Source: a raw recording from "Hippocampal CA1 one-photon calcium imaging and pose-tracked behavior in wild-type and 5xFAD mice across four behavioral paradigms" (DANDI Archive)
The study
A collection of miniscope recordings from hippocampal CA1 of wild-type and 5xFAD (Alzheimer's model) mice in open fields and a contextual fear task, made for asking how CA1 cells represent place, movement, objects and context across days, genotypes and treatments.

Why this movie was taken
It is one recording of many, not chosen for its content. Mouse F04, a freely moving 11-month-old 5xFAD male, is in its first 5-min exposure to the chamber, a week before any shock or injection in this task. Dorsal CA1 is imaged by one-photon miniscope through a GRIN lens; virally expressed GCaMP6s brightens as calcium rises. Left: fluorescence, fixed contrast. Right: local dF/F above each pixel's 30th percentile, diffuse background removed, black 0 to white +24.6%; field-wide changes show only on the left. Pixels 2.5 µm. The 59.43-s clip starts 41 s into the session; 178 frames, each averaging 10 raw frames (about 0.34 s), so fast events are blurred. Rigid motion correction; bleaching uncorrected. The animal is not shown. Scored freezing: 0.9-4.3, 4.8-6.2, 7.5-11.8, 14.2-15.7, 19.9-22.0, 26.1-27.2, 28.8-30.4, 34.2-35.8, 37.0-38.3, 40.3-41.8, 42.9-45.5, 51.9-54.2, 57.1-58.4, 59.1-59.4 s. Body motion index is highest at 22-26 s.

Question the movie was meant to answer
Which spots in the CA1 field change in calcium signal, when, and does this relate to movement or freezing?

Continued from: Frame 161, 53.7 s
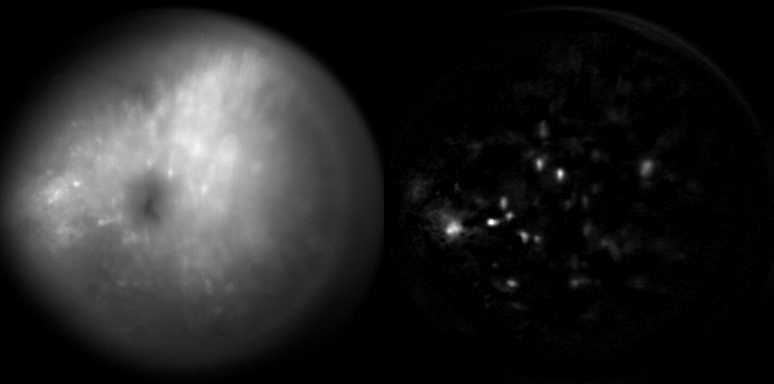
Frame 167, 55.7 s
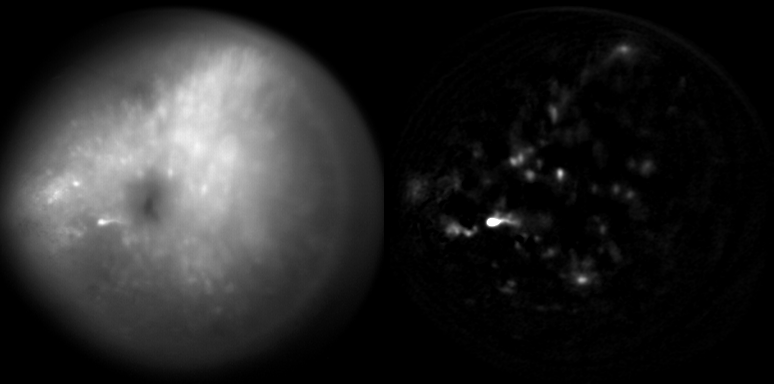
CA1 replaces its pause-time set as the mouse starts moving again, and the persistent cell bursts strongly once more. The cells lit near the pause's start are fading before its end at 54.2 s. Then, by 54.7 s, a source near the upper field edge, an elongated cell above the dark patch and a neighbour of the upper-border cell appear. A row of cells follows across the patch by 55.1 s. By 55.7 s a haloed cell below the patch strengthens, the one that fired at 28.2, 39.3 and 48.7 s, each time during movement between pauses, and part of the group above the patch returns with it. Recurring position or action could drive them. Edge ripples begin around 54.4-54.7 s, so the faint streak linking the edge source to the elongated cell may be a process or shifted tissue.

The persistent cell brightens from 54.7 s, and by 55.4 s its process relights, also in raw fluorescence, as expected if bursting raises calcium in soma and dendrite. As before, its rise comes close to the haloed cell's. The winding thread beside it peaks earlier, near 55.1 s, supporting separate activity. The bushy source loses its halo and halves its signal in under two seconds, making an astrocyte less likely than I suggested.

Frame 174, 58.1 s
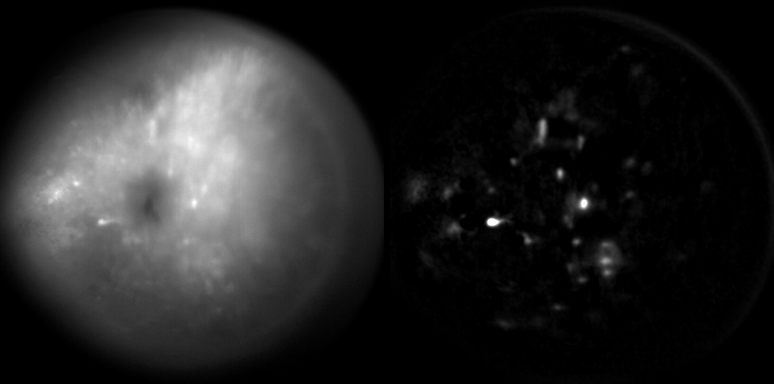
CA1 swaps another set of cells across the switch from movement to pausing, while the persistent cell's latest burst wanes. That neuron stays above the dF/F ceiling, but its process shortens and its body shrinks by 58.1 s. The winding thread also fades. The group beside the upper border peaks near 56.1 s and the haloed cell below the patch dims after it, as expected when firing stops.

A cell below the patch is bright by 57.1 s, at the scored pause's onset, then declines. Well inside the pause, a cell across the patch appears at 57.8 s and passes the ceiling at 58.1 s, also in raw fluorescence. A nearby arc becomes several spots in a shared halo, probably adjoining cells with neuropil. These staggered onsets argue against one synchronous pause signal.

An elongated source above the patch grows from 57.4 s and gains a parallel partner. A bright field rim suggests tissue motion, but the steady upper-border cell holds position and the elongated source shows in raw fluorescence, favouring calcium.

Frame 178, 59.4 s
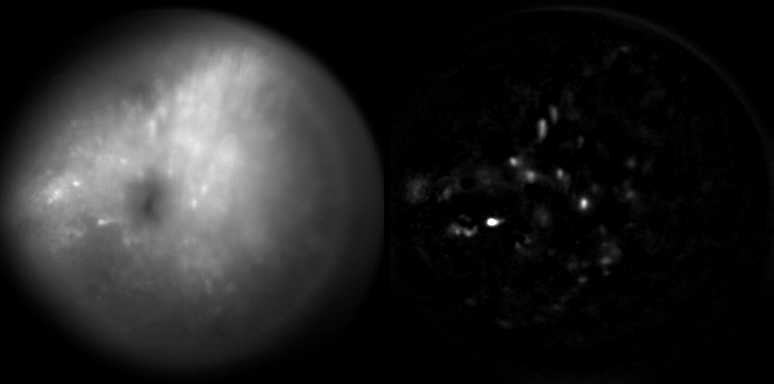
CA1 closes the clip with one more partial exchange as the mouse stops pausing, moves briefly and pauses again. The cell across the dark patch that burst during the last pause eases only slightly after it ends at 58.4 s, while the haloed group below it dims, as GCaMP6s would once firing stops. The persistent cell remains past the dF/F ceiling with a short process, but its raw signal keeps falling from its 56 s peak, so the last burst is clearing.

The winding thread beside it relights abruptly at 59.1 s, also in raw fluorescence, without a matching surge in that cell, again favouring a separate neuron's neurite. A source on the patch's upper border appears in the same frame, too close to the new pause at 59.1 s to order. Its neighbour flares by 59.4 s, also in raw fluorescence. The elongated source fades slightly as another parallel partner sharpens above it. Faint glow inside the patch suggests a small focus shift too.

Across this minute, cells changed within pauses, within movement and across their boundaries, so neither state fixes the ensemble. Yet some groups returned together, and new responses tended to start when the mouse had been moving a few tenths of a second before. Without the mouse's path, place coding remains untested.

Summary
CA1 carries information through sparse bursts in changing subsets of pyramidal cells, while inhibition keeps most others quiet. GCaMP6s reports each burst as a fast calcium rise and a decay lasting a second or more. In this mouse's first minutes in the chamber, active cells turned over continually, but many fired more than once. Cells beside the dark patch exchanged activity at 0-5 s, another set followed at 8 s, and a cluster-side row stayed elevated from about 10 to 16.5 s. After vigorous movement at 22-26 s the active map resembled the earlier one very little. Two sets then recurred: one at 39.3-39.6, 48.7-49.0 and, in part, 55.7 s, during movement; another at 34.2 and 51.7-52.0 s, at pause onsets. One neuron between the cluster and the patch lit at 28.5 s and burst again from about 33.6, 38.6, 48.4 and 54.4 s on slow decays. A second, on the patch's upper border, switched on near 37.6 s and stayed raised to the end. A beaded, winding structure lit near 33, 37-38, 46, 55 and 59 s.

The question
Partly answered. The movie shows where and when signal changes: the patch border (0.0, 16.5 s), the cluster-side row (16.5 s), the persistent cell (29.2, 59.4 s), and the winding thread and a branched process (48.0 s). Neither movement nor freezing holds a fixed ensemble: cells switched on before, during and after pauses, and the set changed within vigorous movement (23.5-24.8 s). There are two population-level relations. New responses were rarer when the mouse had already been freezing: it was freezing 0.3-0.7 s before only about 25-33% of onsets, against 45% of the clip, lower than in any time-shifted comparison. The same held in this mouse's later memory test, but not clearly in two other 5xFAD mice that froze less, so it needs more data. Field-wide raw fluorescence rose with body motion (r about 0.65), as it also did in other mice, including wild-types; neuropil input or mechanical and optical effects could cause this. GCaMP6s decay and averaging blur boundaries, and tissue motion affects some sources. Place coding cannot be judged without the mouse's path.

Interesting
First, the recurring sets. The map at 39.6 s resembles that at 49.0 s more than any other pair of well-separated moments (r about 0.74), and a different trio returned at two pause onsets. A place or action the mouse repeated would explain both; intrinsic sequences are an alternative. Aligning these returns to the behaviour video would separate them.

Second, the persistent neuron stayed bright for most of 28.5-59.4 s, but every renewed rise began between scored pauses, so slow calcium clearance carried it through pauses. It could be hyperactive, an interneuron, or a cell tuned to place or movement. Sources raised for over 20 s also occur in a wild-type clip, so duration alone does not point to amyloid. Extracting its trace across sessions and aligning it to position would help.

Third, the winding thread brightened independently and repeatedly. It is probably another neuron's neurite; a dystrophic neurite near amyloid is a guess. Two-photon imaging with a plaque dye, or registered histology, could test this.

Fourth, two sources changed slowly. The brightest clustered point, part of the earlier row, exceeded the ceiling around 25 s and faded by about 40 s, while the oval source inside the patch was nearly steady to about 20 s, halved during the vigorous movement and was gone by about 32 s. Slow glial or non-spiking calcium is possible, but a focus change at that movement is equally plausible. A calcium-independent reference fluorophore and a glia-restricted GCaMP would separate these.

